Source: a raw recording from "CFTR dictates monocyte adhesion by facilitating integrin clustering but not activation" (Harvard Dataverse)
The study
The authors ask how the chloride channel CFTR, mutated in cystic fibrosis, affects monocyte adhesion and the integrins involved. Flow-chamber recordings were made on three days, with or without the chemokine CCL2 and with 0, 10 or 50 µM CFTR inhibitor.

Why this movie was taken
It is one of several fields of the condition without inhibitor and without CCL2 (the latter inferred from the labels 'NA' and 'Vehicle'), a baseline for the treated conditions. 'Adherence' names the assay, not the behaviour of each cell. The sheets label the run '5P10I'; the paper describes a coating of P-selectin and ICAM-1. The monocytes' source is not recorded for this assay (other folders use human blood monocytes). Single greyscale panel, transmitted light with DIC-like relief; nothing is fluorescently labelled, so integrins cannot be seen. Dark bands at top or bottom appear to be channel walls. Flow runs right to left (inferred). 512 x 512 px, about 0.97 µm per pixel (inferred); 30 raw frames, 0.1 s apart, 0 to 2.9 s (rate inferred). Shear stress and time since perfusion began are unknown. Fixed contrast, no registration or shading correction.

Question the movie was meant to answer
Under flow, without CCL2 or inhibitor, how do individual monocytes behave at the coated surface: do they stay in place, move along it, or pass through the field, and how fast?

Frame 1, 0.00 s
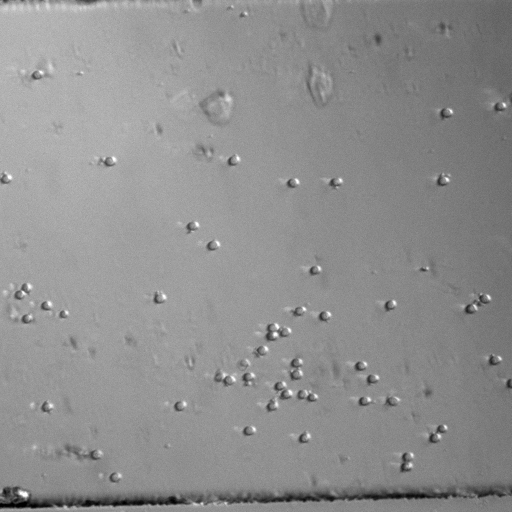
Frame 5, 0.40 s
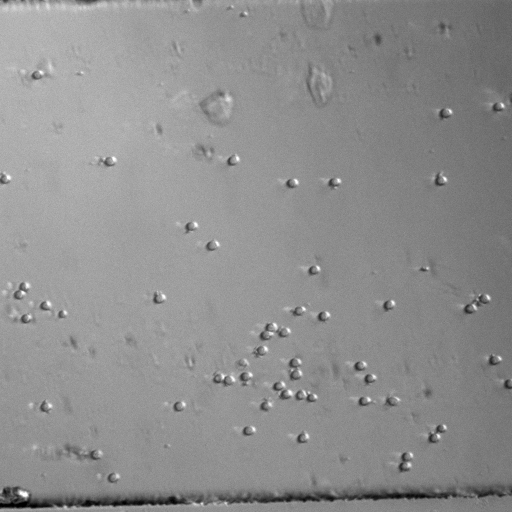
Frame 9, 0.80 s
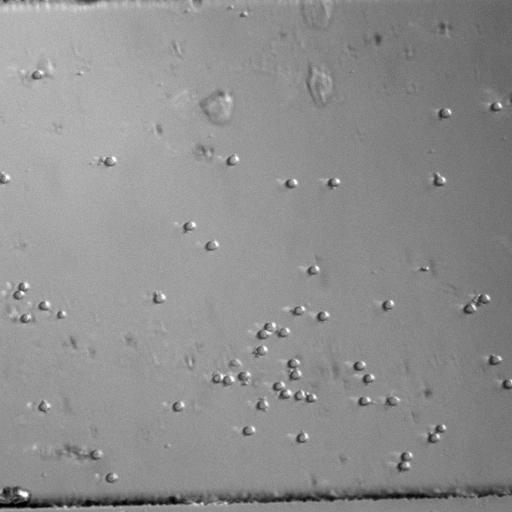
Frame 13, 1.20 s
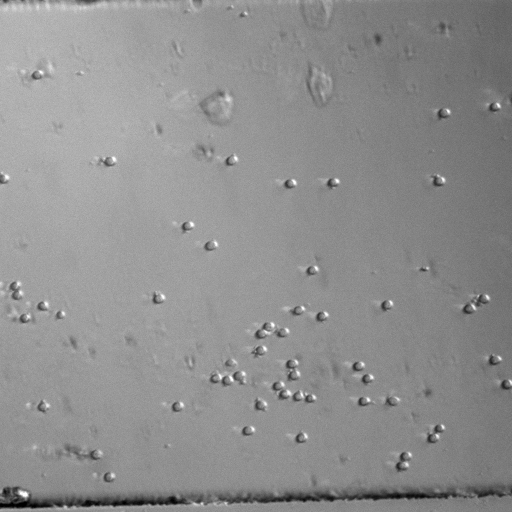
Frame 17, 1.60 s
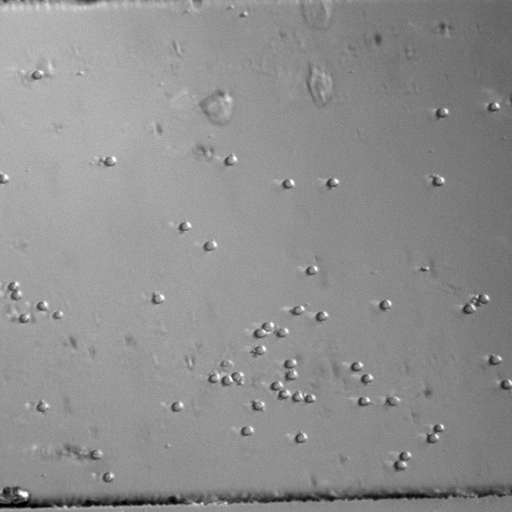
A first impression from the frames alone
Touching monocytes swing around a slower partner to its downstream flank, and one pair then nearly stops. Seen: in three groups, one cell starts beside or upstream of its partner and ends on its downstream side while the partner moves much less. In the trio, the lower cell covers roughly 6-7 µm in the first 0.4 s, slows stepwise, and after about 1.9 s both it and its partner barely move. Near the lower wall, the lower cell advances about 10 µm while its partner advances only about 2-3 µm. Inference: the slower cell may act as a pivot through cell-cell adhesion (for example L-selectin-PSGL-1) or hydrodynamic coupling, and the flank position may shelter the mobile cell or add a second adhesive contact. Untreated cells would then slow partly through neighbours rather than the coating, which matters when the clip serves as a CFTR baseline.

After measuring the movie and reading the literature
Touching rolling monocytes overtake and weakly synchronise
Rolling monocytes that touch change places about as often as two independently rolling cells would (10 of 44 pairs, 9.6 expected) and do not roll more slowly, but their small starts and stops tend to coincide (31 of 44 pairs).

The deciding tests, L-selectin or PSGL-1 blockade and diluted cells, do not exist in this dataset, so why touching monocytes affect each other is untested. What can be tested is how they move.

On a P-selectin/ICAM-1 surface, the first reader saw three touching pairs in which one cell swings around a slower partner. The movements are real: 13.5 versus 6.4 um in the trio, 10.7 versus 3.7 near the wall, 21.0 versus 6.5 downstream. Two details were overstated. Only one of three pairs clearly changes streamwise order, and the trio's lower cell slows from 12.9 to about 1.3 um/s instead of stopping.

A pivot needs a fixed centre distance, and this fails in three of three pairs (trio 8.6 to 11.3 px, wall 10.4 to 12.4, downstream 10.4 down to 9.4 and up to about 12.5). Order changes occur in all six movies, in 10 of 44 touching pairs; 9.6 are expected if the partners moved like random isolated rolling cells. Rotation per second also matches chance (7.0 versus 6.4 degrees). One measurement leans the other way: over the whole clip, 12 of 44 pairs turned more than 30 degrees, against 15% by chance. That null ignores sideways motion and crowding, so some extra turning remains possible. Touching cells do not roll more slowly: within-movie difference +0.16 um/s (CI -0.18 to 0.50). The worry that neighbours bias the CFTR baseline is not supported for mean rolling speed. Strong stops were commoner in touching cells (3 of 94 versus 2 of 385), but with a threshold picked from the trio, so arrest is unsettled.

Contact does seem to transmit force. Speed steps of touching pairs correlate (r=0.22, CI 0.11-0.33; positive in 31 of 44), not those of pairs 16-30 px apart (-0.01) or of time-shifted partners (-0.06). Side-by-side pairs alone are not distinguishable from zero. Tracker cross-talk is too small to cause it. When the downstream cell jumps, the trailing one speeds up by 0.97 um/s (19 pairs), and the reverse gives 1.14 (22 pairs). Pushing explains the second; following could be cell-cell bonds or shared flow.

The best reading, about 75%, is ordinary overtaking by separately rolling cells plus weak contact coupling, counted on one day in six short fields seen in projection. The source article could not be opened and the record is silent. The closest opened work describes tumour cells caught on the downstream side of adherent neutrophils, with reduced drag on contact (PMC3281875); only step synchrony between rolling monocytes is left as possibly new.

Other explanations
1) Cell-cell adhesion (for example L-selectin-PSGL-1) as pivot. For: when the downstream partner jumps, the trailing one speeds up by 0.97 um/s (CI 0.15-1.82, 19 pairs) or 1.94 (CI 0.69-3.63, 15 groups, stricter choice), 0.04 beyond 16 px; excess of >30 deg turns. Against: distance not conserved in 3 of 3, order changes equal the null, no molecule is visible. As cause of the swing about 12%; as part of the coupling about 40%.
2) Steric push plus hydrodynamic coupling. For: trailing jumps also move the leader (1.14, CI 0.39-1.99, 22 pairs; 1.76, CI 0.14-3.75, 17 groups); falls with distance; approaching pairs are pushed apart sideways (+1.1 px, n=7). As main cause of the coupling about 55%.
3) Downstream flank shelters and slows the cell. Trio only. Large slowdowns in 10.6% of 94 touching and 6.5% of 385 isolated cells, strong stops (v0>6, v1<1.5 um/s) in 3 of 94 versus 2 of 385: this leans towards the first reader, but the threshold was chosen to match the trio and no significance test was run. Average speeds do not differ. About 15% for the trio.
4) Tether kinetics or patchy coating slowed the trio by chance: about 45%.
5) Drift or tracking error: excluded at this size.

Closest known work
Nearest opened: PMC3281875 (passages): near-wall flow around a melanoma cell colliding with an adherent neutrophil; moving tumour cells tend to be captured on the downstream side, and drag falls when cells touch. Same: contact and downstream flank under flow. Differs: tumour cell and firmly adherent neutrophil. Left as new: only the synchrony of speed steps between two touching rolling monocytes, which I did not find in ten short abstract searches; that is weak evidence of novelty.
PMC4928115 (opened, passages): tether breaks cause microjumps in single rolling neutrophils on P-selectin. Same: jerky rolling; differs: no pairs.
PMC4569560 (abstract only): model of melanoma-neutrophil bonds and repulsion. PMC6527602 (abstract only): L-selectin review. Leukocyte secondary tethering through L-selectin-PSGL-1 is established knowledge; I opened no primary paper on it.

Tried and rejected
Fewer arrests in touching than isolated objects was dropped because isolated stationary objects include debris; only moving cells were compared. Lateral closing in separating touching pairs (-0.66 px, CI -1.44 to 0.09, n=19) overlaps zero and near pairs (-0.21). Rotation null of a check used isolated objects including slow ones; repeated with moving cells only over 2.9 s, where order changes still match but >30 deg turns exceed the null. Grouping pairs by cluster left 44 separate groups, so the correlation interval is unchanged (0.11-0.33); pairs in one movie still share a chamber. All pairs come from one experiment day. Angle strata were made after seeing the result and the flow-aligned one has n=6.
EXCERPTING AND PROJECTION: a 2.9 s clip shows only slices of longer encounters and cannot show whether pairs later part or arrest. The view is from one side along the optical axis, so height and true membrane contact are unseen; 'touching' means centres within 12.5 px. No averaging or registration was applied to the raw frames; two-frame steps smooth speeds over 0.2 s equally in all pairs, and time-shifted and distant pairs show no positive correlation.

